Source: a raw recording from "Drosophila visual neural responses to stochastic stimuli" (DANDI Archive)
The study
The authors image neurons of the motion-detection circuit in living flies viewing visual stimuli, and alter ion channel expression in single cell types to ask how the timing of excitatory and inhibitory inputs sets the speed tuning of motion detection.

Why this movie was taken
It is one of many recordings in the collection, not chosen for its content. The female fly is, going by its label, a genetic control: slo RNAi transgene with no target cell type. Two-photon imaging (930 nm) of the optic lobe; direction-selective T4 (light edges) and T5 (dark edges) neurons express GCaMP6f, brighter when calcium rises. Left: fluorescence, fixed contrast. Right: dF/F against each pixel's 25th percentile in this clip, -48.2% (black) to +640.4% (white), dim pixels damped. 195 frames, 0 to 59.69 s, each averaging 4 raw frames (about 0.31 s) at a stated 13 Hz (series header says 3 Hz, taken as an error). Only raw frames 1-780 of 12762 are included. Which stimuli were shown, and when, is not stored; stripes or uniform flicker are probably stray stimulus light. Stored frames appear motion-corrected, which can leave black margins and jumps; bleaching is not corrected. 1 px smoothing; scale not recorded; orientation may be rotated or mirrored.

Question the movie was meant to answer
Does calcium in T4 and T5 neurons of this control fly change during the visual session, and if so, where and when?

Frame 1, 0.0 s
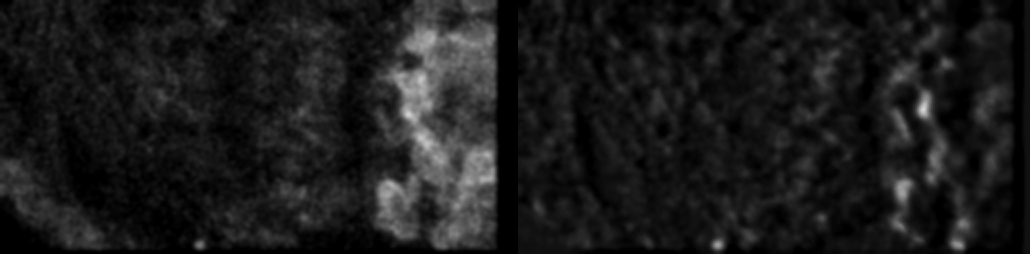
T4 and T5 are the fly's first direction-selective neurons. T4 dendrites in the medulla compare light-edge signals from neighbouring points in visual space, and T5 dendrites in the lobula do the same for dark edges. Both send axons to the lobula plate, where four layers each receive one preferred direction. Known work shows that excitatory and inhibitory inputs arriving with different delays create this selectivity, so input timing should influence the preferred speed. The slo gene encodes a calcium-activated potassium channel that helps repolarise neurons. This fly carries the slo RNAi transgene without a driver for a target cell type, so its circuit should show the normal response.

At the start, GCaMP6f signal is strongest in a lumpy mass at one side of the field, with a fainter band at the opposite corner and weakly labelled, grainy tissue between. The mass could be densely packed T4/T5 processes or cell bodies; one frame cannot settle which. Most tissue is near its low reference level, suggesting little widespread calcium elevation. The raised dF/F is confined to thin streaks and spots along the mass's inner border, where a slight tissue shift could mimic calcium, so local activity is possible but unproven.

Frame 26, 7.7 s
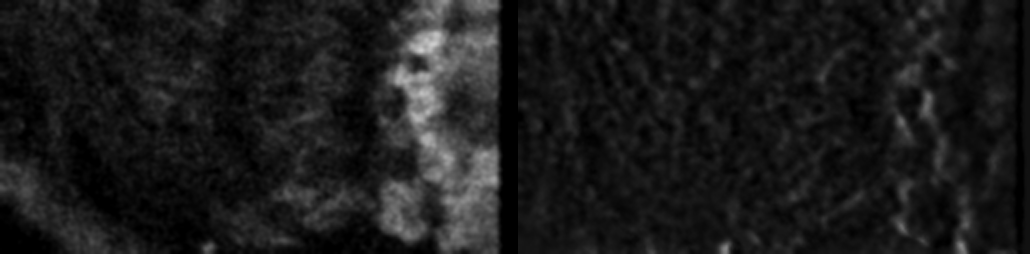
T4 and T5 neurons show no clear calcium response over these 7.7 s. A burst of motion-driven input should raise GCaMP6f across a group of terminals or dendrites and then fade within about a second, as is known for this indicator. Instead, the labelled mass keeps the same lumps and gaps, and the grainy tissue beside it only flickers near its reference level.

The raised dF/F remains as thin outlines around the same rounded profiles along the mass's inner border, barely filling their interiors. That persistence weakens the case for local activity: the tissue probably sits slightly differently here than in the later frames that help set the reference. The outer part of the mass dims slightly after the first second or two, which could be a small calcium decline, bleaching or slight movement. The neurons may be seeing no effective moving edge, but without stimulus times their silence cannot be interpreted further.

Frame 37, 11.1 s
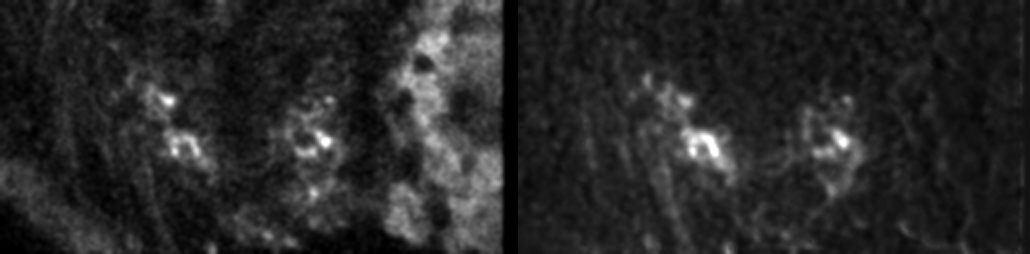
T4 and T5 neurons have now produced their first clear calcium response. The grainy tissue stays at reference through 10.5 s. At 10.8 s faint fibres and one bright bead appear near one field edge, and by 11.1 s two separate patches farther in have brightened sharply, so activity is already travelling away from that edge. GCaMP6f fills rings and beads, probably synaptic swellings or small neurites, and fine parallel fibres beside one patch rise weakly, perhaps axons carrying the same activity. Tissue shift cannot explain this onset, because the signal has new, compact structure while the neighbouring mass stays in place and in focus.

The grainy tissue is therefore probably neuropil. The mass, which has not responded so far, is more likely cell bodies, where calcium signals are usually weaker. Its thin outlines largely disappear by 8.3 s, supporting the earlier tissue-shift explanation.

The confined patches suggest a local stimulus driving a small retinotopic group of cells. The pair might be two lobula plate layers, or neighbouring neuropils, responding to the same place. Without stimulus times, a visual trigger remains an inference.

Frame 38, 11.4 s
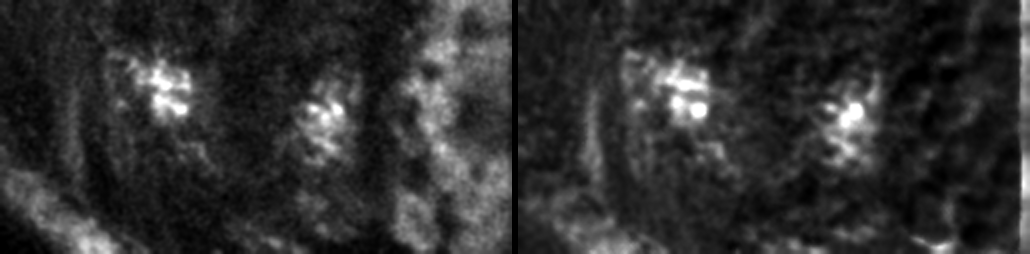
T4 and T5 activity has moved through the neuropil, as expected if a moving edge passes from one retinotopic neighbourhood to the next. In both patches the brightest GCaMP6f shifts the same way: the ring that dominated the larger patch fades to a faint remnant while beads beside it, weak at 11.1 s, become the brightest points, and the smaller patch loses its trailing end. Cells are probably being recruited in sequence as calcium clears from those excited first. The shared direction strengthens the idea that the two patches map the same visual place, although it does not show which layers they are.

The corner band now joins in. Its GCaMP6f signal roughly triples, strongest at the end nearer the edge where the response began, so it is probably another T4/T5 compartment serving the same visual place. A fibre farther from the larger patch brightens too, perhaps an axon between the two.

The cell-body mass starts to shift only now, after the response is under way. It moves a short distance and against the direction of the activity, so sideways shift cannot carry the advance, though a focus change may hasten the ring's loss.

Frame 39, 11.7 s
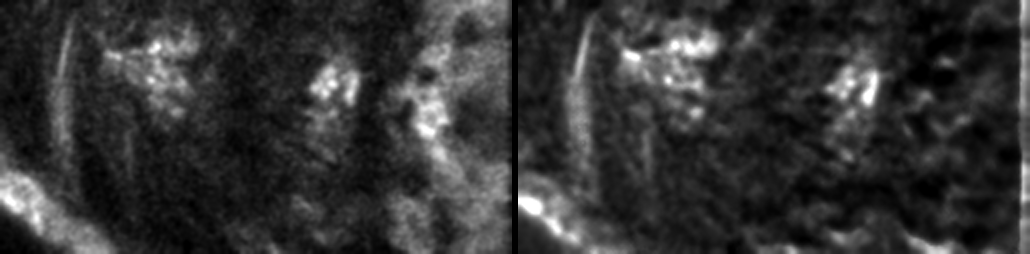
T4 and T5 activity keeps travelling through the neuropil, in the same direction as before, as a continued pass of an edge across neighbouring retinotopic positions would produce. In the larger patch, the beads that dominated at 11.4 s fade, and the strongest GCaMP6f is now along the leading edge and in one spot at the patch's outer corner. The smaller patch's peak advances by a similar distance while its trailing half dims. Fading behind and brightening ahead suggest successive cells being recruited, and the matched step in both patches strengthens the shared-map reading.

The corner band's peak also moves, from the end that lit first to the far end, where the signal more than triples. A wave along the band in step with the neuropil suggests that T4/T5 dendrites or axons there are excited in the same order. The fibre beyond the larger patch shows a longer, brighter stretch, perhaps an axon linking them.

One cell body on the mass's inner border brightens for the first time, possibly calcium reaching a soma. The whole mass has shifted further, against the activity's direction, so movement opposes the advance rather than creating it; a focus change may still alter brightness.

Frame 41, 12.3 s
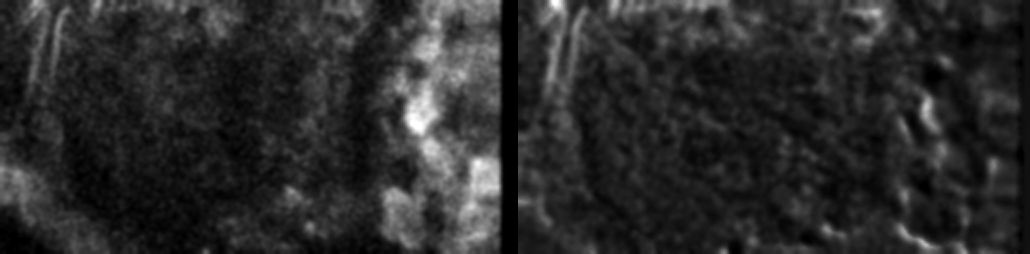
T4 and T5 activity sweeps on to the edge of the imaged neuropil and then largely disappears. At 12.0 s, the larger patch's strongest GCaMP6f is in beads ahead of their 11.7 s position, partly cut off by the field edge, while the smaller patch has weakened to a faint leading tip and a diffuse trail. By 12.3 s, only weak remnants are left near that edge and the neuropil behind is close to reference. Successive recruitment followed by calcium clearance would produce this, as if a moving edge had passed on to cells outside the view. The corner band fades in the order it lit, its far end last, which suits the same travelling activity. The fibre resolves into two parallel strands.

The mass of cell bodies is no longer silent. The soma on its inner border is about 60% brighter than before the response, and by 12.3 s a second soma at the outer edge has brightened by a similar amount. Calcium may be reaching these somata as the neuropil goes quiet. The tissue is still displaced, and strongly so at 12.0 s, so a focus change could alter these values and could hasten the loss in the neuropil.

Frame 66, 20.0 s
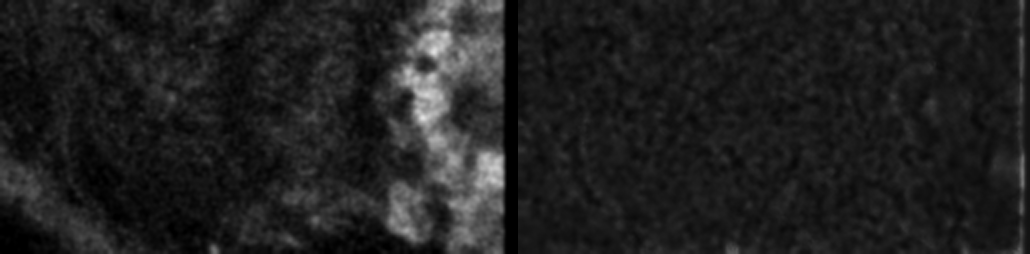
T4 and T5 cell bodies stay active after the neuropil falls silent. From 12.6 s the soma on the inner border fades only slowly, while the one at the outer edge brightens further, holds until about 18 s and is still above its earlier level at 20.0 s. Both keep their places as the neighbouring mass returns to its earlier position, so their brightening is probably calcium. A soma's large volume probably clears calcium slowly; the cells may instead be firing on their own.

The neuropil shows no new response from 13.5 to 20.0 s, and the beads, paired fibres and corner-band signal of 12.3 s are gone. Calcium clearance after the stimulus has passed would explain this quiet.

From 16.3 to 18.5 s the tissue shifts by about a third of a cell body's width, with relief-like edges and a jump of the field margin, yet no bright beads or fibres appear. Displacement alone therefore does not reproduce the earlier event, which favours real calcium activity, although a different depth shift remains possible.

Rounded profiles with dimmer centres suit cell bodies whose nuclei hold little GCaMP6f. Without stimulus times, the quiet could mean no effective motion.

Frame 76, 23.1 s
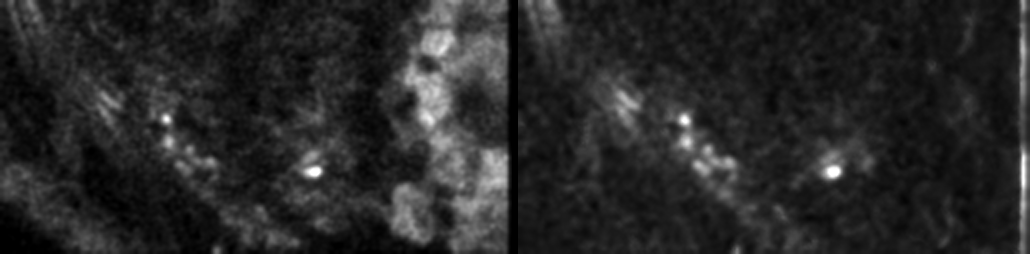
T4 and T5 neurons respond again, about 12 s after the first event began. The neuropil stays at reference through 22.5 s. At 22.8 s parallel fibres beyond the neuropil and a weak spot nearer the presumed cell bodies appear, and by 23.1 s GCaMP6f is bright in a chain of beads and in one compact spot, both farther from the edge where the first response began. The advance therefore starts in the same direction as before. The beads are probably synaptic swellings and the fibres neurites of the same active cells, so local motion may again be driving matched places in two layers or neuropils.

The cell bodies keep their positions and focus throughout this onset, which favours real calcium entry over a tissue shift.

The corner band stays near its resting level, unlike in the first event, and the bright fibres run along a different path. A different set of T4/T5 cells may therefore be active, though a slightly different depth is possible. The recurrence suggests a repeated stimulus, but two events cannot establish a rhythm.

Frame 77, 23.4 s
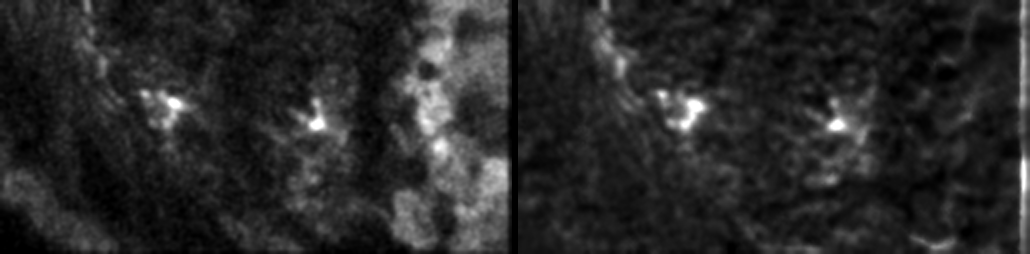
T4 and T5 activity travels through the neuropil again, which now gives this second event a direction. Both sites advance together within 0.3 s: the chain of beads gives way to a brighter, open ring further along, and the compact spot is replaced by another that has moved the same way. Both paths run roughly parallel to the cell-body border, as expected if an edge recruits successive retinotopic neighbours within layers. Weak, diffuse GCaMP6f signal remains behind the smaller site, probably calcium still clearing from the cells excited first. The fibre signal also extends forward into a beaded strand, perhaps axons of newly recruited cells.

The cell bodies show sharper relief-like dF/F edges but move far less than the activity, so sideways tissue shift cannot carry both sites forward. However, the trailing beads vanish quickly for GCaMP6f, so a focus change probably adds to their loss. The repeated paired advance strengthens the case for a moving stimulus, though none is confirmed.

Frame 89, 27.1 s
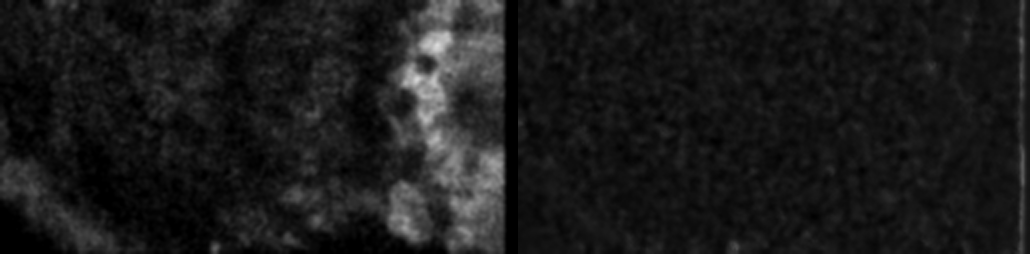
T4 and T5 activity leaves the imaged neuropil again and the cells return to rest. By 24.0 s the larger site's ring is gone, and weak GCaMP6f signal remains only at the field edge it was heading toward, with a faint trail behind. The smaller site has faded to a diffuse haze. By 24.6 s both are near reference, and no new response appears through 27.1 s. The second event therefore repeats the first in direction and in its roughly one-second duration, which would suit a repeated moving edge. The corner band stayed near rest throughout, so the stimulus or the cells it drives may not be identical.

At rest, the neuropil shows four faint bands running alongside the presumed cell bodies, grouped in two pairs. In both events the two active sites lay in the outermost bands. Four parallel bands are what the lobula plate would show, with T4/T5 axons of one preferred direction in each layer (PMC5997761), so the pair is probably two layers driven together.

In both events the tissue shifted only after activity had begun, and against its direction. A brief focus change may still have sped up the fading, but it is an unlikely source of the signal.

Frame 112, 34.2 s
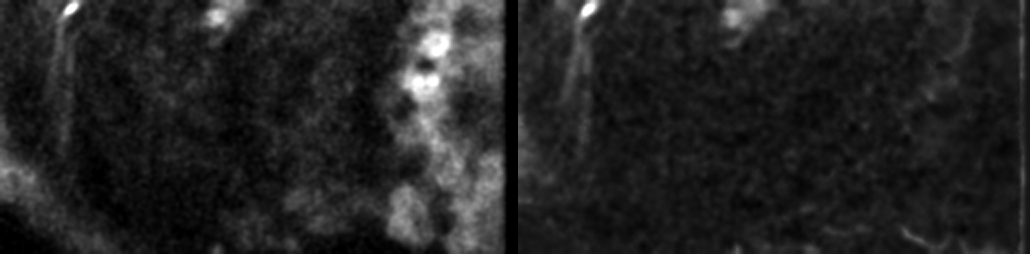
T4 and T5 neurons respond for a third time, and two cell bodies brighten first. These two profiles beside a dark gap rise at 33.5 s and peak at 33.8 s, about 50% above rest, while their neighbours stay unchanged, the mass keeps its position and the neuropil is still near reference. This is convincing somatic calcium. The cells may belong to neurites outside the view that the stimulus reached earlier, or may be firing on their own.

By 34.2 s intense GCaMP6f signal appears in a compact spot where two fibres converge and in a cluster of beads nearer the presumed cell bodies, both at one field edge, so part of the active group probably lies outside the view. This is the edge at which the first two responses ended. The near end of the corner band begins to brighten too, while the two somata start to dim. The three responses begin 11 to 12 s apart, which fits a repeating stimulus, although this onset gives no direction yet.

Near 28.0 s the tissue shifted briefly by about a third of a cell body's width and no response followed, so displacement alone does not produce these signals.

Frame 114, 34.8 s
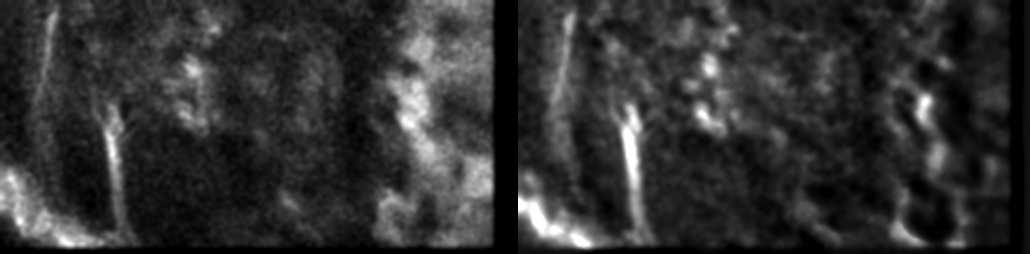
T4 and T5 activity now spreads inward from the field edge, giving this third response a direction opposite to the first two. At 34.5 s the first fibres and the bead cluster brighten strongly. By 34.8 s that cluster has faded, GCaMP6f fills scattered beads deeper in the neuropil, and the first fibres dim as a separate forked fibre lights up. This fibre was already faint in nearly the same place 0.3 s earlier, so calcium rising in it is plausible, as is the plane settling onto it. Its fine branches point toward the neuropil and its trunk reaches the corner band, suggesting neurites that link two T4/T5 compartments.

The corner band also brightens, and its peak extends along it toward the trunk's base, the reverse of its first-event order. Fibres, beads and band advancing together would suit successive retinotopic cells recruited by an edge moving the other way. The beads now lie mainly between the two bands used before, so other layers, and thus other direction preferences, are probably active.

The cell bodies show strong relief-like edges and the field margins shift, so movement contributes to the detail. The two bright somata fade, as calcium clearing after their brief peak would produce.

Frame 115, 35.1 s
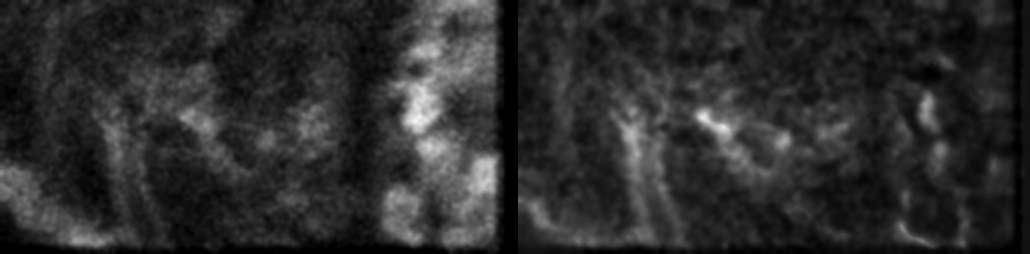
T4 and T5 activity moves further in from the field edge, extending the third response as a sequence of cells. The beads nearest that edge fade, while GCaMP6f signal persists at the lower end of the earlier cluster and now runs on from it as a chain curving around a dark gap. A diffuse patch nearer the cell bodies also brightens, ahead of the faint haze present there at 34.8 s. This again gives two sites advancing the same way, as expected if a moving edge recruits matched positions in two layers or compartments.

The forked fibre keeps its place but loses much of its brightness, and a weaker parallel strand appears on its neuropil side, perhaps the neurite of a newly recruited neighbour. The corner band dims too. Calcium clearance could contribute, but such a steep loss in 0.3 s is fast for GCaMP6f. With the cell bodies also changing outline and the field margin shifting, a focus change probably adds to it and may have revealed the second strand.

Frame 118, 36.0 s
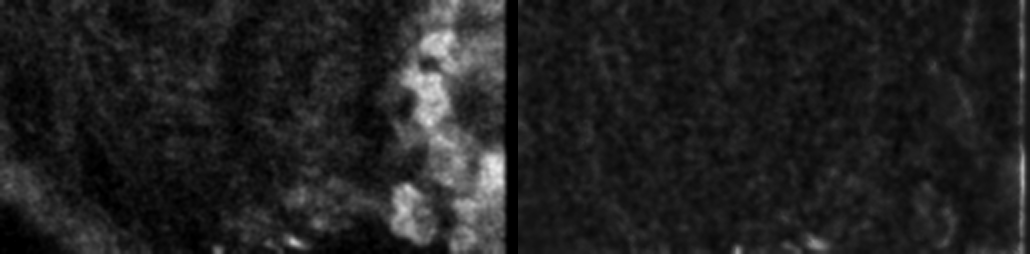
T4 and T5 activity finishes crossing the imaged neuropil and nearly disappears, so the third response enters at one field edge and leaves at the opposite one within about 1.5 s. At 35.4 s the curved chain gives way to weaker GCaMP6f signal further along both sites, with a new compact streak near the far edge. By 35.7 s the neuropil behind is close to reference and one bright spot remains at that edge, still there at 36.0 s. This order fits a moving edge recruiting successive retinotopic cells, with the last spot perhaps a terminal whose calcium has not yet cleared.

The forked fibre is lost first and its parallel strand last, which may reflect their order of recruitment. However, the fibres vanish faster than GCaMP6f decay would readily allow, just as the cell bodies regain their resting outlines and the field margin jumps back. Tissue returning to its usual plane therefore probably hastens the ending, and the edge spot could partly be a structure exposed by that return.

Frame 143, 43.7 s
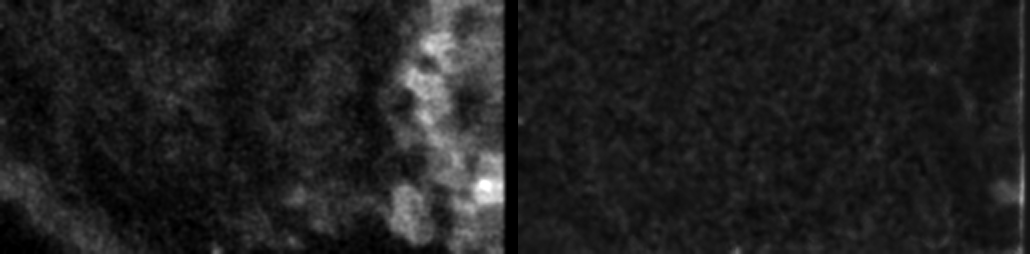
Two neighbouring cell bodies at the outer edge of the mass show calcium signals while the neuropil rests. The first, the same soma that stayed bright after the first response, had begun to rise late in the third response. It is already bright at 36.0 s and strongest at about 37 s. As it fades, the soma beside it climbs from about 38.5 s, more than doubles over its earlier rest by 40.0 s, stays high through 43 s and is partly dimmed by 43.7 s.

The tissue shifts and blurs briefly at 39.1 to 39.7 s without any neuropil response. The somatic signals begin before this and outlast it in the same places, while most neighbours return to their earlier level, so movement is an unlikely cause.

These signals last seconds, whereas each neuropil site brightened only briefly. A soma's large volume probably clears calcium slowly. Because the first soma follows both the first and third responses but not the second, it may belong to a cell driven by those two stimuli; the second soma's later, larger rise could be spontaneous firing or input to neurites outside the view.

The last bright spot of the third response is gone by 37.2 s, which favours fading calcium over a structure exposed by returning tissue.

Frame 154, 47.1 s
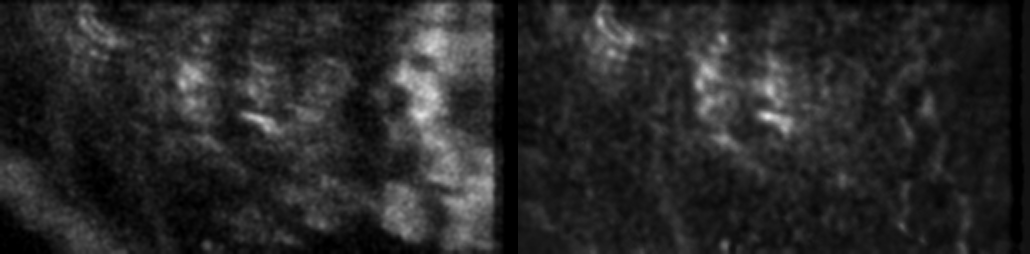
T4 and T5 neurons respond for a fourth time, and again activity begins before the tissue moves. The late-firing soma is still fading at 44.9 s, and the neuropil rests through 45.8 s. At 46.2 s the corner band and a thin strand beside it brighten first, and by 46.5 s GCaMP6f is bright in beads and curved fibres at the field edge. The cell bodies still hold their resting outlines and the field margin has not moved, so a focus change is an unlikely cause, as at the earlier onsets.

By 47.1 s activity has moved inward at two sites, a beaded chain around a dimmer centre and a short streak nearer the cell bodies, as a moving edge recruiting successive retinotopic cells would produce. The direction is that of the third response. Both sites lie in the inner resting bands rather than the outermost pair used by the first two responses, so the layers in use appear to follow the direction of travel.

The corner band is already dim. Tissue displacement now joins in, perhaps because the fly moves. Onsets about 11 to 12 s apart favour a repeating stimulus.

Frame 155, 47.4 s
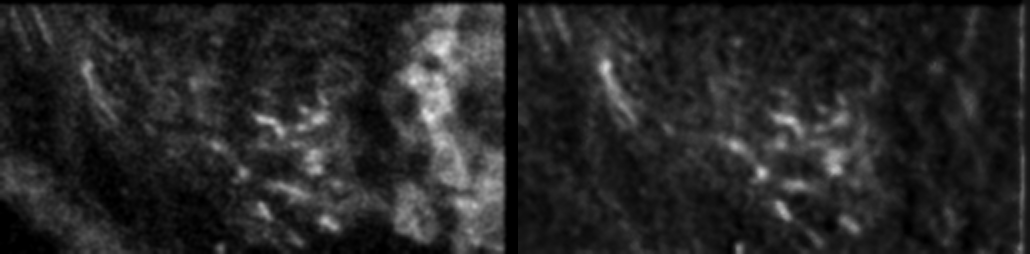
T4 and T5 activity advances through the neuropil again, so the fourth response is now a travelling sequence too. The beaded chain fades almost completely, while its faint tail brightens into two compact beads and GCaMP6f fills new beads and short curved pieces further along, nearer the cell bodies and toward the far field edge. This is what a moving edge recruiting successive retinotopic cells would produce. The two sites now merge into one scattered group, so the two-layer reading cannot be tested here.

The short streak stays bright in nearly the same place, probably a neurite or terminal whose calcium has not yet cleared, which is more typical of GCaMP6f than the chain's loss within 0.3 s. A fibre lights up further along the same side, with faint parallel strands beyond it, perhaps neurites of newly active cells. However, the cell bodies change outline and the field margin jumps, so a focus change probably sharpens the beads and fibres and hastens the chain's loss.

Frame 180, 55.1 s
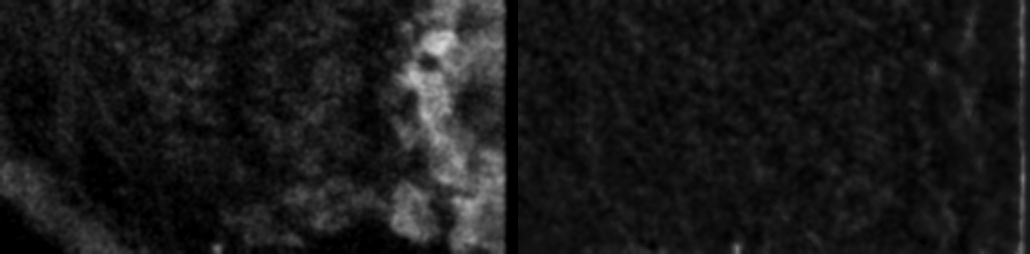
T4 and T5 neurons return to rest after the fourth response, and the neuropil stays quiet through 55.1 s. By 48.6 s the beads, curved pieces and fibres have nearly gone, along with most of the tissue displacement. Faint GCaMP6f traces remain at some of the same positions at 48.6 and perhaps 49.8 s, though they barely exceed the flicker. Residual calcium in structures lying near the resting plane would explain them, but the steep drop before 48.6 s could still owe something to refocusing.

At 52.6 s the tissue shifts without a neuropil response: the cell bodies blur and show strong relief-like edges, the field margin jumps, yet no beads or fibres appear. As at 17.5 s, displacement alone does not create the pattern, which supports real calcium activity, although a different depth shift remains possible. No soma shows a sustained rise like the late one after the third response, so that signal is not a regular sequel. With onsets 11 to 13 s apart, a fifth response is not yet due.

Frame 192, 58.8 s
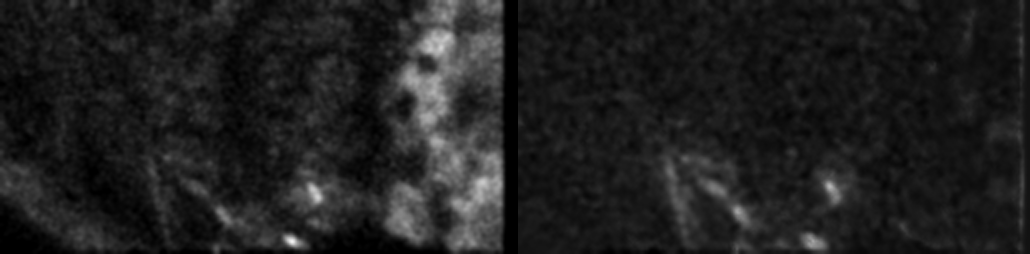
T4 and T5 neurons respond for a fifth time, at about the expected moment. The neuropil stays at rest through 58.2 s, then by 58.8 s GCaMP6f is bright in two compact spots, one at the field edge and one nearer the cell bodies, and in a beaded strand with fine fibres that converge deeper in the neuropil. This edge is where the first response began, opposite to the edge where the third and fourth entered, and the arrangement closely resembles that first onset. The strand and its fibres are probably neurites of the same active cells, and the separate spots perhaps synaptic swellings.

Onset comes about 12 s after the fourth response. Five events at intervals of roughly 11 to 13 s make a regularly repeated stimulus more likely than spontaneous firing, although this clip holds no stimulus times. The return to the first layout suggests a cycle of four stimuli lasting about 48 s.

The cell bodies keep their places at this onset, which again favours calcium over refocusing. The outer soma that fired late after the third response starts to rise at 58.5 s, modestly, perhaps because its neurites outside the view are already excited.

